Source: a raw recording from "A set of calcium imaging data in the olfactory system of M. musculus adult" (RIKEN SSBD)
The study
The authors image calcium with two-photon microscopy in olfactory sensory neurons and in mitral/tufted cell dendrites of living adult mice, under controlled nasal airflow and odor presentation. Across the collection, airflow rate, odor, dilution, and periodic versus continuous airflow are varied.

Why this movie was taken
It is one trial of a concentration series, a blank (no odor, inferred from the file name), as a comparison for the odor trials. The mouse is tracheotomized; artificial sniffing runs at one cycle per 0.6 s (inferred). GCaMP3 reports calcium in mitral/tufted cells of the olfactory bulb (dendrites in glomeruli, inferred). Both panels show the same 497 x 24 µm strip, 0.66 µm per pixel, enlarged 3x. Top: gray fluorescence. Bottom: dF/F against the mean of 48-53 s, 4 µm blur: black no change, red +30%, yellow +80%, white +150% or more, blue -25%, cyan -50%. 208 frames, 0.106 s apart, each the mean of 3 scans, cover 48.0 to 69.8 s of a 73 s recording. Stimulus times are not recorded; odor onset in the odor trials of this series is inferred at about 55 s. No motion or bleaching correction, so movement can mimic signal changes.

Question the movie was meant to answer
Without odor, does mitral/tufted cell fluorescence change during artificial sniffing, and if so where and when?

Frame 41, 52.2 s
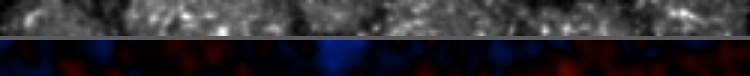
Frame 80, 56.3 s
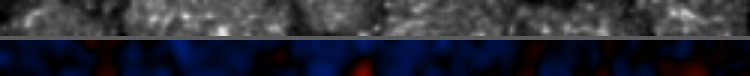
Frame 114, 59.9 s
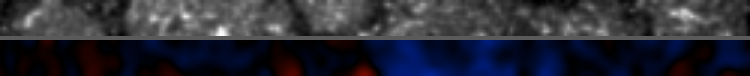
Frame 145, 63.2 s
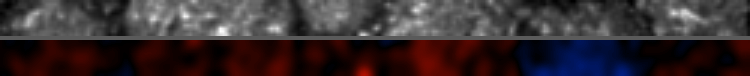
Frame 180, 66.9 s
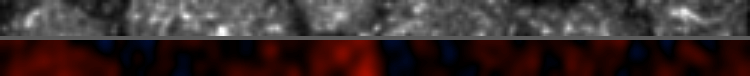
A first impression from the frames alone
One glomerulus gives an odor-like sustained calcium step in a blank trial. Seen: near 55.2-55.3 s this tuft's sniff-paced peaks jump from about 8-11% to 16-22% above its mean. The elevation starts abruptly on a beat, lasts about 6 s, then fades over two or three beats near 61 s. The full-rate kymograph shows the same block, so sparse sampling of the beat does not create it. The neighbour rises for only two beats, the other tufts show no such step, and the bright dendrites keep their pattern. Inference: onset near the inferred odor time points to a very sensitive receptor type meeting residual odor or a pressure change at valve switching. A spontaneous rise in drive is the alternative. If it is locked to the valve, blanks in this series are not neutral controls for this glomerulus.

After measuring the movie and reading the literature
Glomerulus brightens in a no-odor trial, cause unknown
In one no-odor trial, one of six smell-processing units imaged in a mouse's olfactory bulb suddenly brightened for about six seconds near the usual odor time, and a single trial cannot tell a chance fluctuation from a response to stray odor or the odor valve.

The cause cannot be settled: this is one trial, no stimulus times are recorded and no sibling movie is available. What follows separates what is seen from what is not tested.

Seen. Mitral/tufted dendrites brighten and dim with each artificial sniff without odor. In 1 of 6 tufts, at the right end, the whole-sniff average jumps from +1% to +20% in one beat and +26% in the next, against a prior beat-to-beat SD of 2.3%; it stays high about ten beats and is gone by 61.9 s. All 21 patches of the tuft take part. Sideways shift is under 0.1 um and the bright dendrites keep their pattern. The step is in the gray panel, so dF/F scaling did not make it, and an identically sampled tuft lacks it. A calcium rise is inferred; focus and blood flow are not excluded.

The first reading left out what followed. At 61.6 s this glomerulus steps down 25% and its neighbour 20%; both stay low for almost 5 s and jump back at 66.4 s by 17% and 24%. Their slow levels are correlated before (0.73) and after (0.97) the block. Abrupt steps of this size therefore occur away from 55 s too.

Evidence against a chance onset must be given equal room. Before 55 s no tuft makes a step of 15% (0 of 6 positions), and when the event itself is removed from the surrogates a large rise somewhere on that beat occurs in only 7% (14% within one beat), rather than 14-15% and 26-27% with it included. The later low period could be ordinary post-odor inhibition. Stray odor, solvent or a valve effect would give the fast onset and local effect. A general flow change is less likely because beat size in tuft D, the most precise comparison, does not rise, though A-C are too variable to judge. I put spontaneous change at 0.47, stimulus-locked at 0.45, optical or movement causes at 0.08.

The nearest opened paper, on artificial inhalation in mice, reports clean-air responses, fluctuating baselines and incomplete odor clearance: precedents for both. Spontaneous activity survives olfactory-nerve block and basal forebrain stimulation raises firing for seconds, but adjacent mitral cells burst asynchronously, which counts against a spontaneous whole-tuft step. The source paper was not reachable.

What remains new is modest: a blank trial in which 2 of 6 tufts make large, partly shared steps while keeping the sniff rhythm. Beat size follows level in all six tufts, so that link is general. Several blanks aligned to valve times would decide.

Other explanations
1. Stimulus-locked response: residual odor, solvent or vial odor, or a flow/pressure change at a valve. Probability about 0.45. For: timing at the inferred onset, which chance matches in only 7-27% of surrogates depending on choices; onset within one beat; about ten beats of elevation; largely one glomerulus; later undershoot. Against: no stimulus record; the neighbour's larger trough (-26%) follows a weak rise of its own; the rise at 66.4 s, also in A, has no known trigger. A general flow change would probably alter beat size in other tufts; in A-E the high-block change is not beyond two SE (A x1.04+/-0.15, B x1.02+/-0.10, C x1.18+/-0.24, D x0.95+/-0.04, E x1.07+/-0.07), but only D and E are precise enough to say much, and this does not weigh against odor.
2. Movement or focus change, about 0.04. Against: mean lateral shift under 0.1 um, pattern kept, sharp tuft borders. Axial shift is not testable in a single plane.
3. Local blood-flow or light-path change, about 0.04. For: mean and beat size scale together. Against: onset within one beat, D unaffected, and in the neighbour's low state beat size (x0.68) falls more than the mean (x0.81). No calcium-insensitive channel to test it.
DATA PROCESSING: dF/F normalisation cannot create it (present in the gray panel). Three-scan averaging gives 5.7 frames per sniff, so sampling could vary apparent beat size, but D, sampled identically, shows no step. The excerpt stops at 48-69.8 s, leaving too little baseline to measure the natural step rate. The 24 um strip cannot show whether whole glomeruli change.

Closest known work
Nearest: PMC6597857 (opened in passages): mouse, artificial inhalation, two-photon; some tufted cells respond to clean air, baseline levels fluctuate within a trial, and small transients after odor are attributed to incomplete clearance. Same: precedent for both leading explanations. Left as new: an abrupt, six-second step of a whole imaged tuft in a blank, with large steps shared with its neighbour; not seen in the passages read.
PMC3166066 (opened in passages): rat bulb units keep spontaneous activity, respiration locking and, usually, slow oscillation with a period of minutes under olfactory-nerve block. Differs: single units, slower.
PMC4254087 (opened in passages): rat mitral cells burst for over 100 s, respiration-entrained, adjacent cells asynchronous. Differs: much longer; the asynchrony counts against a spontaneous step of a whole tuft.
PMC3778317 (opened in passages): basal forebrain stimulation raises mouse M/T firing for 2-35 s. Same duration; differs: evoked, units.
PMC3610170 (opened in passages): MTC GCaMP2 signal rises with sniff bursts in clean air across the bulb. Differs: widespread and sniff-driven; here local and at fixed sniffing.

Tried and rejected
Movement, repeated frames and saturation: not the cause. Sparse-sampling alias: rejected by full-rate cycle averages. Selective gain change of the rhythm: not shown, since mean and amplitude scale together. First detector check (10% at one time) failed in A-D; repeated at all positions, 22% is found in 118 of 120 but 10% in only 70 of 120, so smaller steps in other tufts are not reliably detected. Surrogates including the event are circular; levelling it halves the chance rate, and I lowered the spontaneous probability accordingly. A sibling file was refused. The search budget ran out before blank-trial contamination could be searched.

